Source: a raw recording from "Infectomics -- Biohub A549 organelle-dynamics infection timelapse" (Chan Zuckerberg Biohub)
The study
Live A549 human lung adenocarcinoma cells with fluorescent reporters are filmed in 3D on Mantis, a combined label-free and light-sheet microscope, under three conditions: uninfected, dengue virus or Zika virus (each virus at MOI 5), with 81 fields per condition.

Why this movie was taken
It is one field of the dengue well (B3), from a collection made to follow cell and organelle dynamics during infection; it was not chosen for what it shows and may be uneventful. Left panel: fluorescence, green = CAAX-mScarlet (plasma membrane), magenta = H2B-IFP (nucleus). Right panel: label-free phase of the same field, one plane. No channel reports which cells are infected. There are 11 frames, 120 min apart, from 5 h to 25 h after infection (taking the archive's 'hours post perturbation' as the first frame); 0.260 µm per pixel. Fluorescence is a projection that may not span the cells' whole depth, reduced in size, at fixed contrast and gamma 0.7; the brightest parts can saturate. Bleaching, drift and focus are not corrected. Fields of one well can overlap, so they are not independent replicates.

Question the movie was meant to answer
Do the shape, membrane, nuclei, number or phase texture of cells exposed to dengue virus change over this period, and if so, how and when?

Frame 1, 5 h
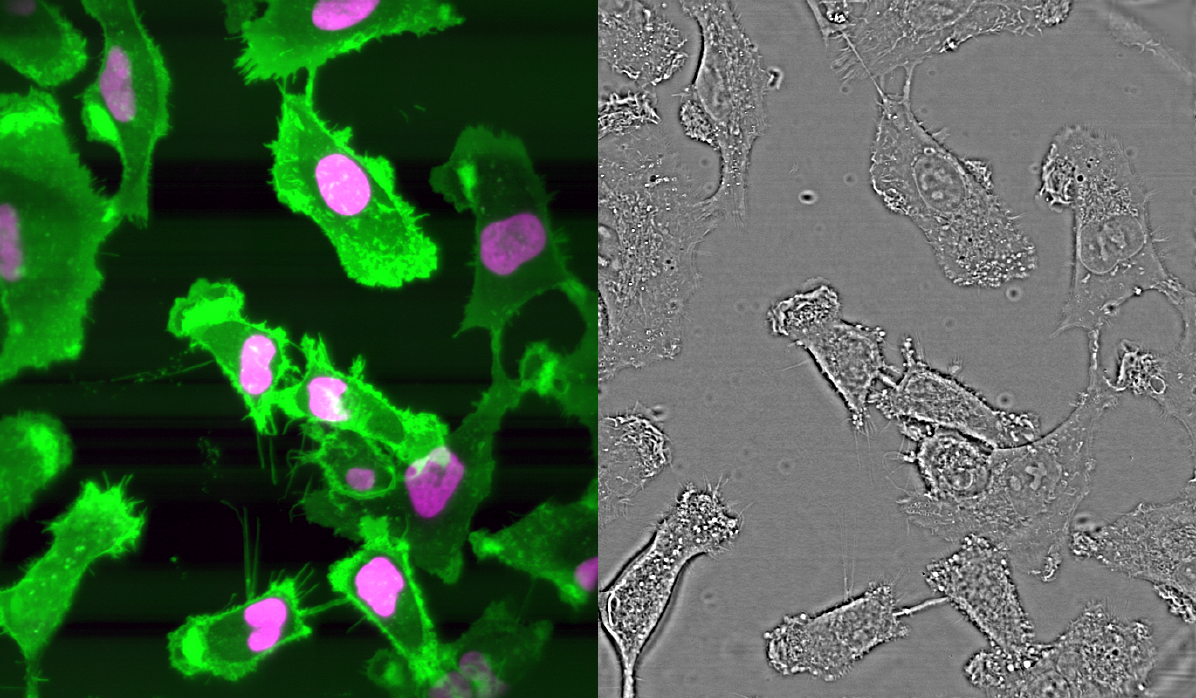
These are A549 cells, a lung adenocarcinoma line that crawls and divides when sparse. CAAX-mScarlet, lipid-anchored to the inner leaflet, outlines the plasma membrane and its protrusions, while H2B-IFP marks chromatin. Dengue virus enters by endocytosis, fuses in acidic endosomes and copies its RNA on remodelled ER membranes in the cytoplasm. From other work, 5 h falls around early translation and replication, before most progeny release. The experiment asks whether that hidden programme eventually alters shape, adhesion, division or survival; at MOI 5 most cells probably met virus, but infection cannot be read per cell.

For now the population looks mostly healthy and motile. Spread, polarised cells carry ruffled, membrane-rich fronts, and fine fibres with membrane specks lie on the substrate beside the central cells, probably retraction fibres and remnants left by crawling. Thin strands join some neighbours, either adhesive tethers or leftovers of division. Nuclei are largely smooth, interphase ovals, some indented, with nucleoli visible in phase in the flatter cells; no mitotic figure is clear. One exception is a small, rounded cell in the central cluster with a shrunken, dim nucleus, possibly dying or being overridden by its neighbours. Reporter brightness differs between cells, probably through expression level and thickness, so it says nothing about infection.

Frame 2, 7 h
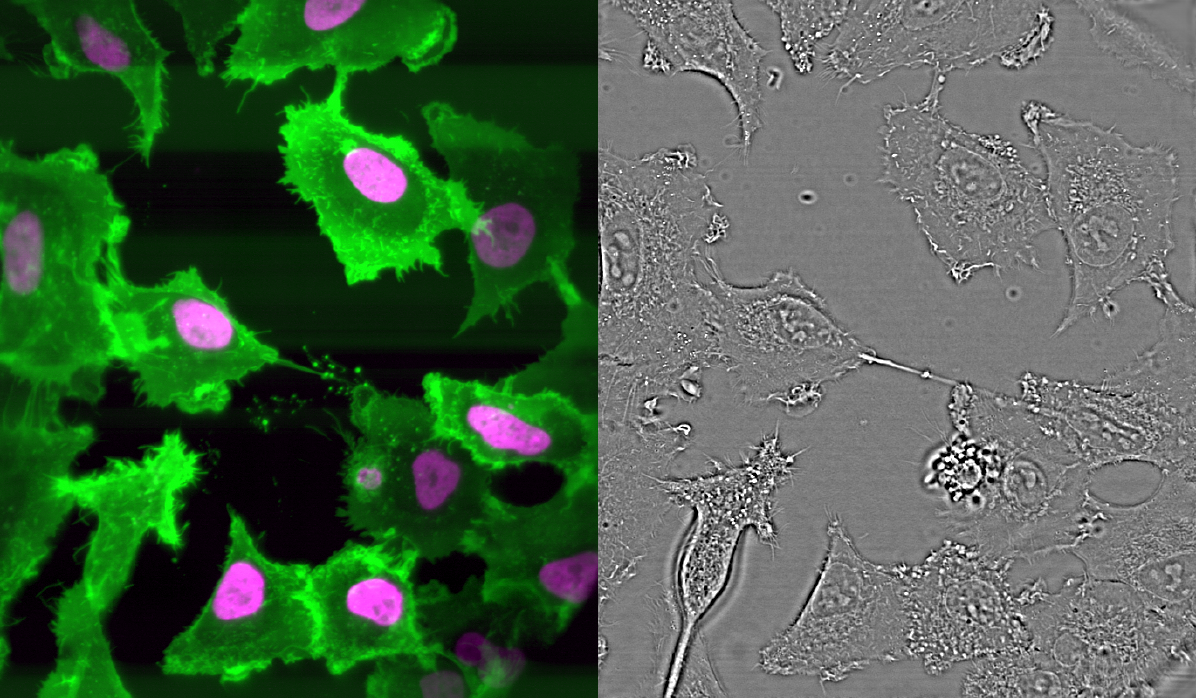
Two cell pairs that were compact and tethered at 5 h have now spread, and their indented, very bright nuclei have become smoother, flatter ovals with clear nucleoli. This looks like daughters re-adhering after recent divisions, which favours the division reading of their connecting strands, though no mitosis was filmed. The lower pair has formed a broad shared border. In the central pair, one cell has crawled over to the large neighbour opposite, drawing out a thin strand with a swelling along it, probably a stretched cytokinetic bridge, though a retraction fibre is possible. The beaded CAAX specks along its path are probably membrane shed from its trailing edge.

The small cell with the shrunken nucleus now looks to be dying: its H2B body is smaller still, and phase shows a rosette of refractile blebs, suggesting apoptosis rather than simple overriding by neighbours. One death cannot be assigned to dengue. Elsewhere cells keep ruffling, migrating and making contacts, so there is no population-wide cytopathic change yet.

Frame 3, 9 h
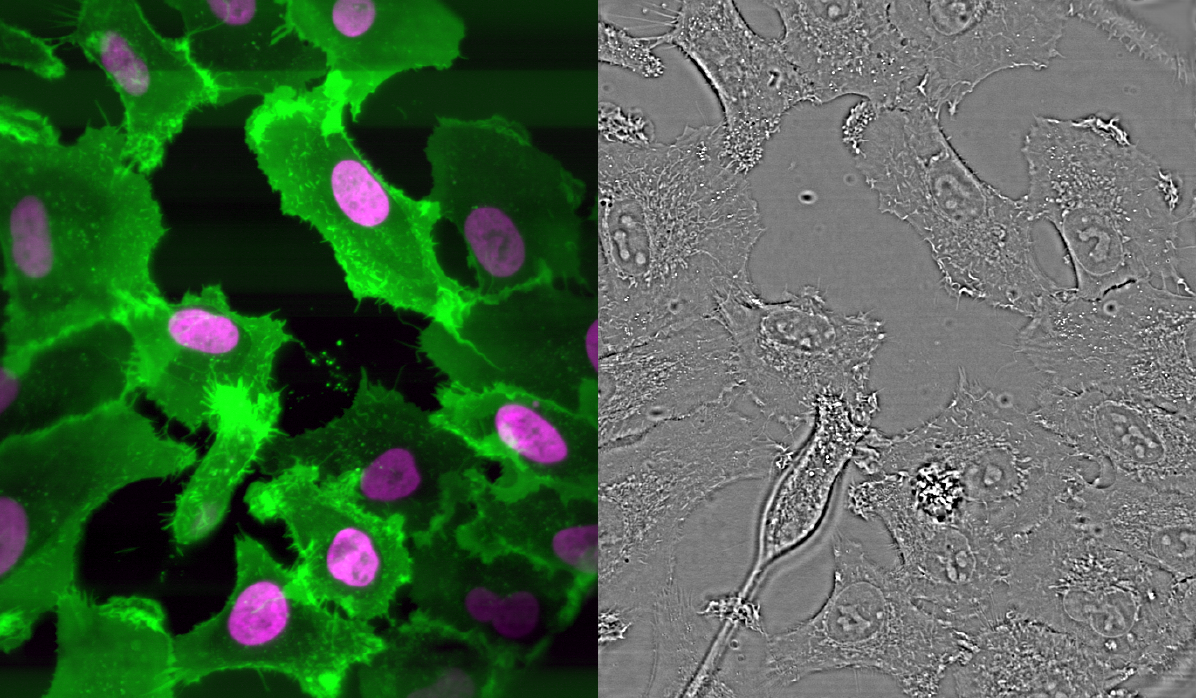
Migration and spreading dominate this interval. The elongated cell left of the central cluster has advanced until its membrane-rich, spiky front meets the daughter that stayed behind in the central pair. CAAX is brightest there, probably because ruffles and filopodia pile up or overlap the neighbour. Phase still shows a long tail that CAAX no longer traces, so the tail may lie outside the projected depth. The cell probably keeps pulling on a rear adhesion, and its narrow shape need not be viral.

The strand joining the central daughters has gone, while some shed membrane specks remain; it probably snapped, retracted or completed abscission, which two-hour sampling cannot distinguish. In the lower pair, one daughter has crawled toward the cluster, keeping contact with its sister.

The dying cell's H2B body is no longer visible and its phase rosette has collapsed into a compact clump on its neighbours, consistent with late apoptosis; engulfment is unproven. Surrounding cells stay flat with intact nuclei and fill gaps, so no general cytopathic effect is visible.

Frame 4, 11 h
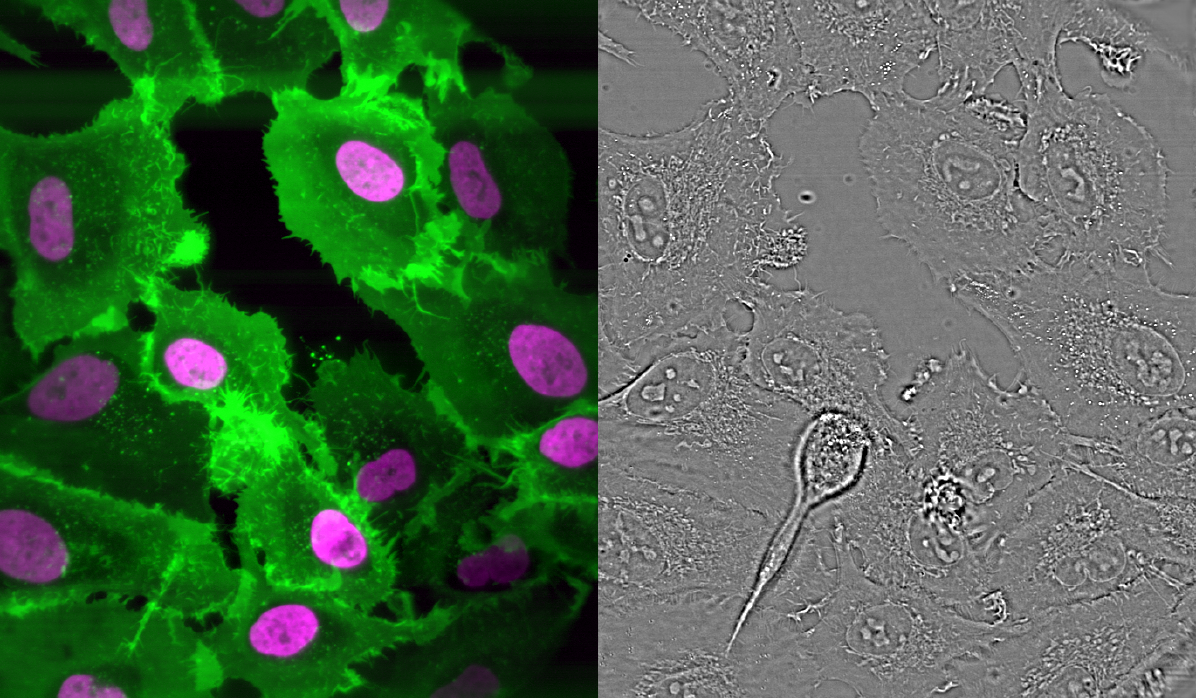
The elongated cell beside the central cluster is pulling in its rear. Its phase body has drawn up into a refractile teardrop, and the tail, which ran out of view at 9 h, now tapers to a free tip. This suggests rear adhesions released while actomyosin contracted. CAAX remains spiky where the body overlaps its neighbours. No H2B nucleus is visible in it, but this says little: even while it was spread, from 5 to 9 h, the cell showed at most a faint patch of H2B near its rear, so its nucleus probably lies above the projected depth or expresses little reporter. Late migration, rounding for division and early detachment all remain open. Neighbours have spread across the ground it left.

Around the central gap, cells mostly close ranks. The upper elongated cell has broadened, pulled back its lower tip, leaving a thin fibre on its neighbour, and piled ruffles along its new contacts. Another cell has moved in from the right, and a lamella from below now reaches the shed membrane specks. The apoptotic clump persists without obvious clearance. Most nuclei remain smooth, but one dim nucleus at the lower right is bilobed, as it already was at 7 and 9 h, so lobing in this field is not only a late feature. There is no clear mitosis or new fragmentation, and one rounding cell among spreading neighbours is not evidence of a general viral effect.

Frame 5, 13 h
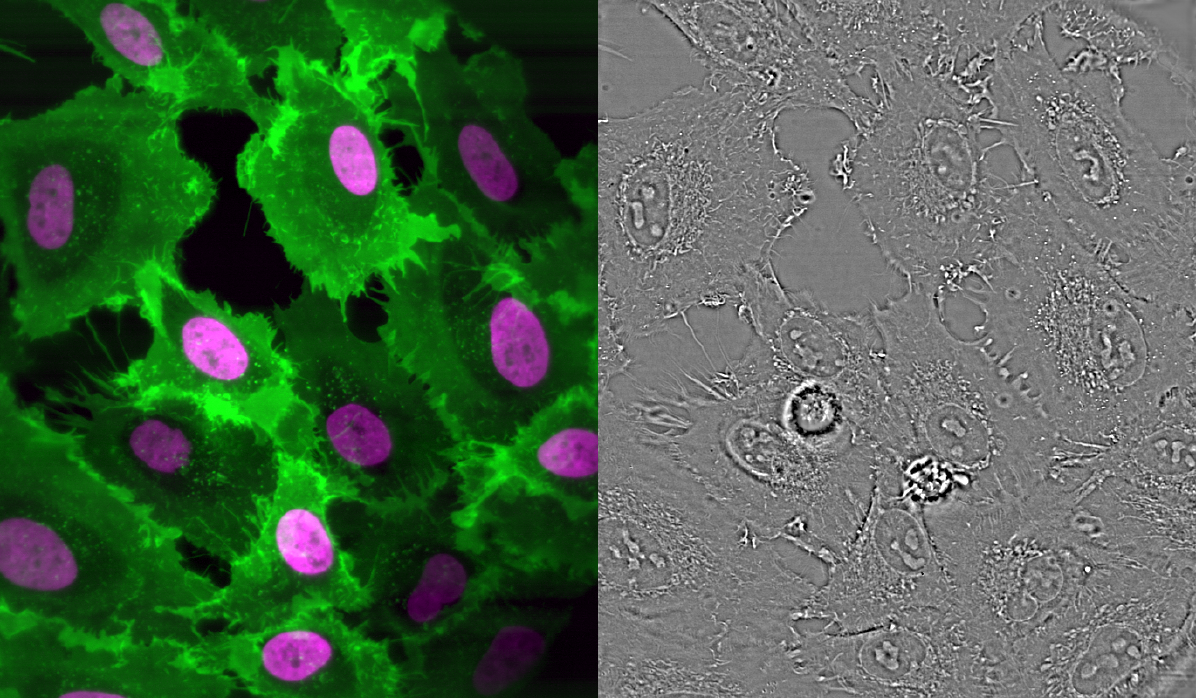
The cell that was pulling in its rear has now lost its tail and contracted into a compact, highly refractile sphere about 14 µm across, lying over its neighbours. This weakens the migration reading. Neither reporter follows it: CAAX shows only the flat cells beneath, with no outline of the sphere, so it sits above the projected depth, and the absence of a condensed H2B plate cannot rule out mitosis. Its small size, smaller than nearby nuclei, and its loss of contact with the substrate make shrinkage with detachment or death more likely. Dengue might contribute, but nothing identifies this cell as infected.

Most neighbours remain spread and mobile. The cell below the central gap has pushed a thin lamella upward to meet the upper cell, narrowing the gap; its indented nucleus has become a broader oval, probably as spreading reduced its constraint. The shed membrane specks are no longer distinguishable there, perhaps covered or taken up. To the left, a cell has crawled inward, opening a new space crossed by retraction fibres. The apoptotic clump persists. Other nuclei remain intact, so no general cytopathic effect is visible.

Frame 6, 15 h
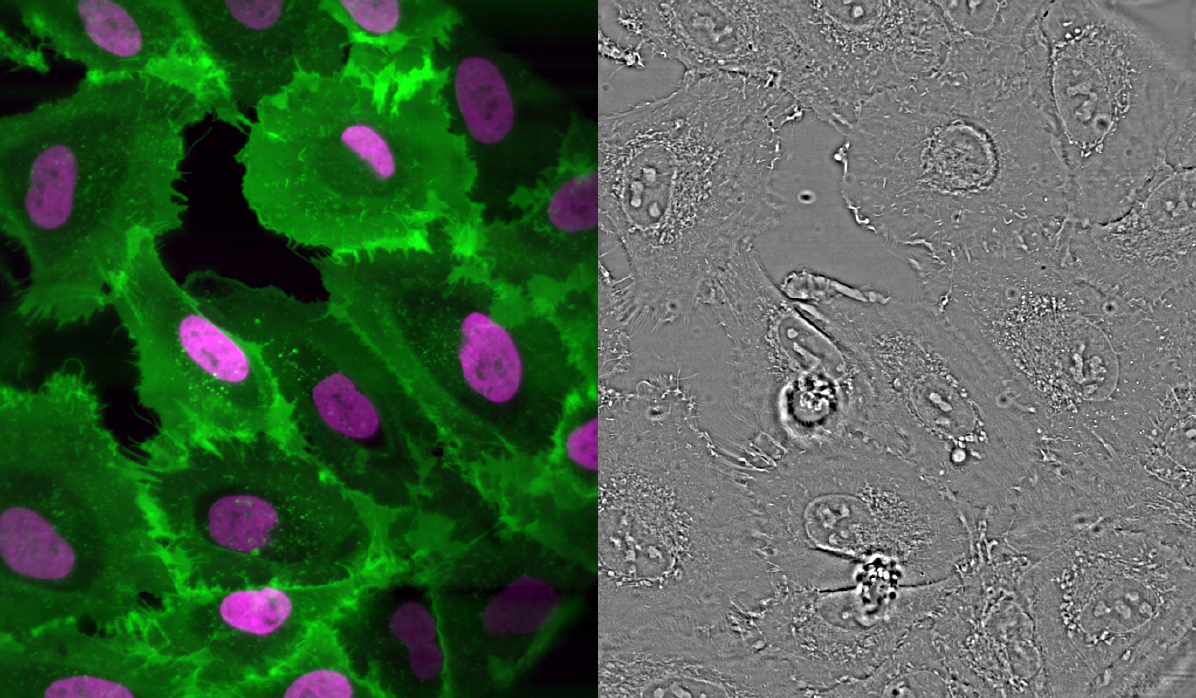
The rounded cell on the left of the cluster now looks to be dying: its smooth, refractile sphere has become dark and bubbly in phase, suggesting blebbing or breakdown. It has stayed round and compact since 13 h without yielding two daughters, which also makes mitosis less likely; H2B cannot help, because the body still lies outside the depth that either reporter covers. Nothing shows that dengue killed it.

Living neighbours keep rearranging. The central cell has elongated and pushed a thin, ruffled lamella into the gap, while the upper cell has withdrawn its lower edge. The neighbour beside the lamella has a narrower, longer nucleus, probably compressed as the cells slide together. Below, a dim-nucleus cell has moved down; the bright-nucleus cell beneath is squeezed into a flat strip with an indented nucleus. The older apoptotic clump appears to have travelled with it, so remains attached.

In the upper cell, H2B is now a compact bar inside a rounder, granular phase outline without clear nucleoli. Early mitosis is possible, but the cell remains flat, and a shallow projection could clip its nucleus. Cytopathic change is still not general.

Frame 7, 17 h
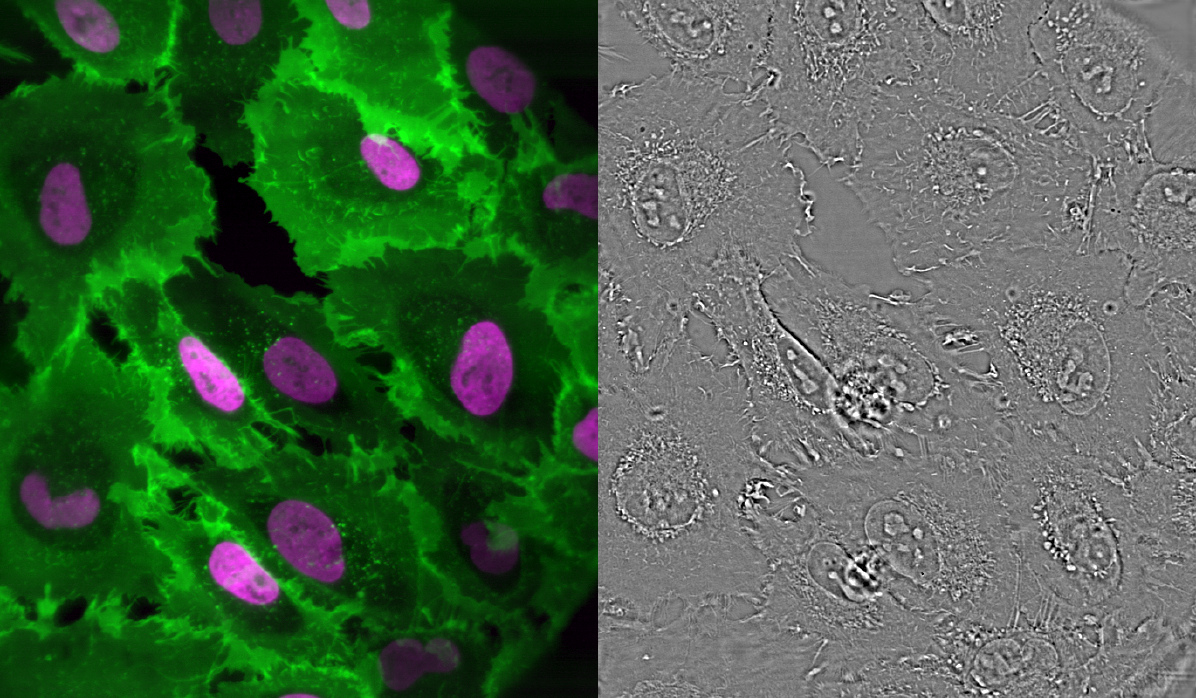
The upper cell has resolved the mitosis question: it still has a single nucleus, now a broader oval, and the cell remains flat. The compact H2B bar at 15 h was therefore more likely transient deformation or a clipped nucleus than early division.

The layer keeps rearranging. The cell left of the central gap has pushed its edge into it, and the lower-left cell has spread upward, largely filling the space beside the cluster. Below, the lower pair have slid until their shared border runs diagonally; both nuclei are now smooth ovals, so the earlier indentation was probably reversible crowding. Small new gaps crossed by fibres suggest local pulling between neighbours. Both dead-cell clumps persist, the newer one displaced onto the central border.

The lower-left cell's H2B has become a horseshoe. Flavivirus replication compartments can indent nuclei, but phase shows a rounder outline here, so clipping of a deformed or raised nucleus is equally plausible. Most other nuclei stay ovoid: a candidate change, not a population-wide effect.

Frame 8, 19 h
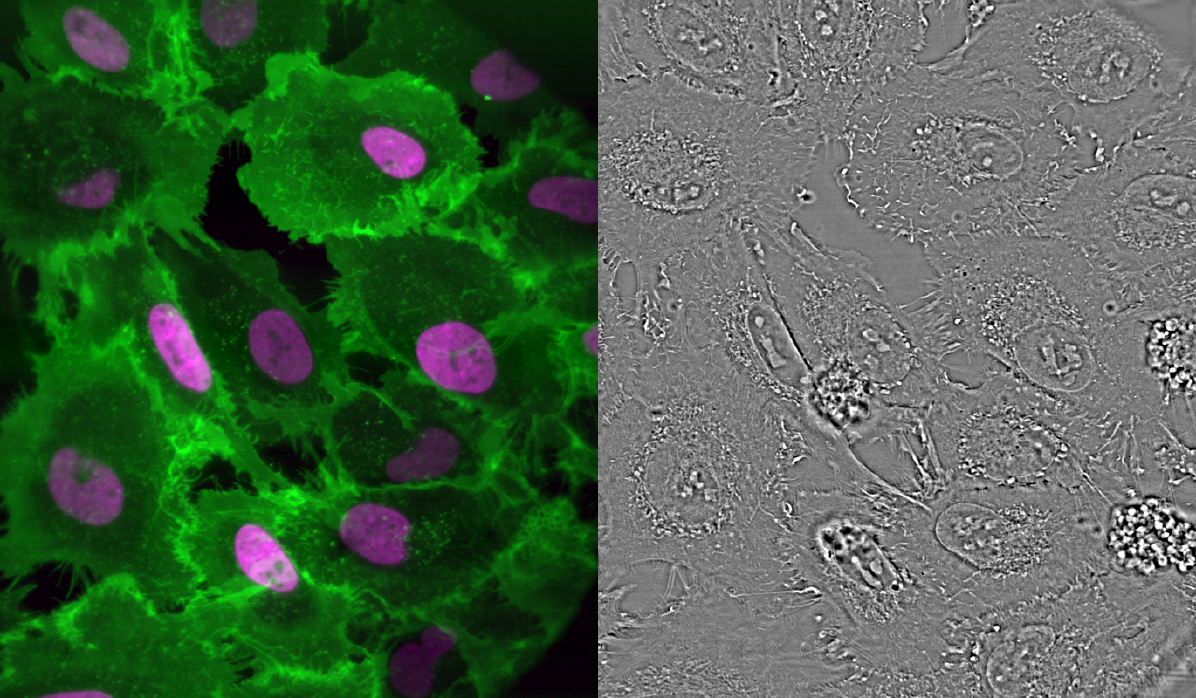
Death is now more conspicuous at the right edge: two large rosettes of refractile blebs have appeared in phase, resembling apoptotic cells. Neither shows a clear condensed H2B nucleus of its own, so they could have died there, been carried in from outside the field or settled from above. Late dengue injury is possible, but neither origin nor infection is established.

The attached cells keep moving. The cell left of the central gap has stretched, its nucleus lengthening, and left a tapered process reaching toward the lower pair, while spaces crossed by fibres have widened around it, probably as contractile cells pull apart. Both older clumps persist; one overlies the bright-nucleus lower cell.

The lower-left horseshoe has become a notched oval, which favours reversible deformation or clipping. The upper-left H2B is now a small crescent, although phase still shows a broad cell body, so clipping is again likely. The dimmer lower nucleus, which was smooth at 17 h, is notched again beside CAAX-positive puncta, much as it was at 13 and 15 h. The dent therefore comes and goes, perhaps as endomembranes crowd against the nucleus; a viral cause is unproven.

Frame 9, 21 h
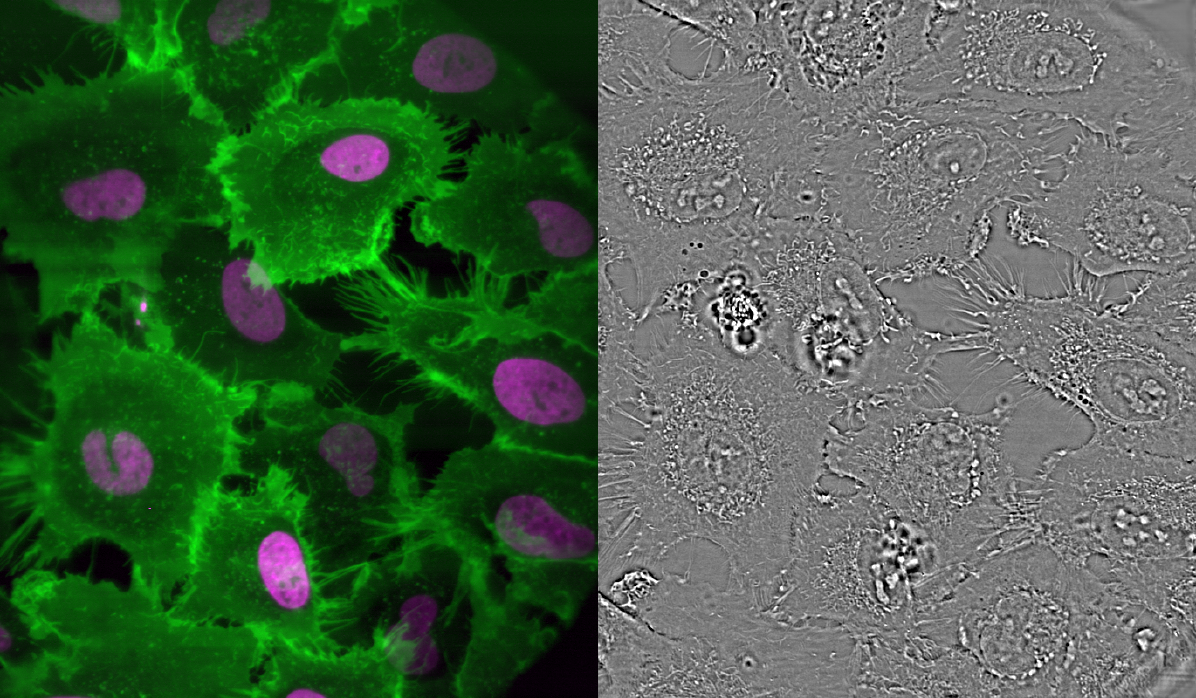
The elongated cell left of the central gap has probably died by apoptosis. Its intact H2B nucleus is gone, and near its former place lie two tiny bright H2B bodies with a refractile, blebbing clump in phase, consistent with chromatin condensation and fragmentation. It was spread at 19 h, so collapse took under two hours. Dengue could be responsible, but infection is unread. The two rosettes at the right edge have left view; they may be loosely attached dead cells, or the flat cells beneath, at least one of which moved about 20 µm toward that edge, may have carried them out.

Survivors rearranged strongly. The upper cell advanced across the old gap and now overlaps the central nucleus, while its right-hand neighbour pulled away, leaving fan-like retraction fibres and a new space. Contraction and weakened contacts probably outpace spreading there.

The lower-left nucleus is deeply cleft again, so I was too quick to favour clipping; a persistent fold, pressed in by perinuclear organelles or viral membranes, is plausible. The dim nucleus below the centre now appears bilobed, whereas the upper-left crescent has refilled, supporting clipping there.

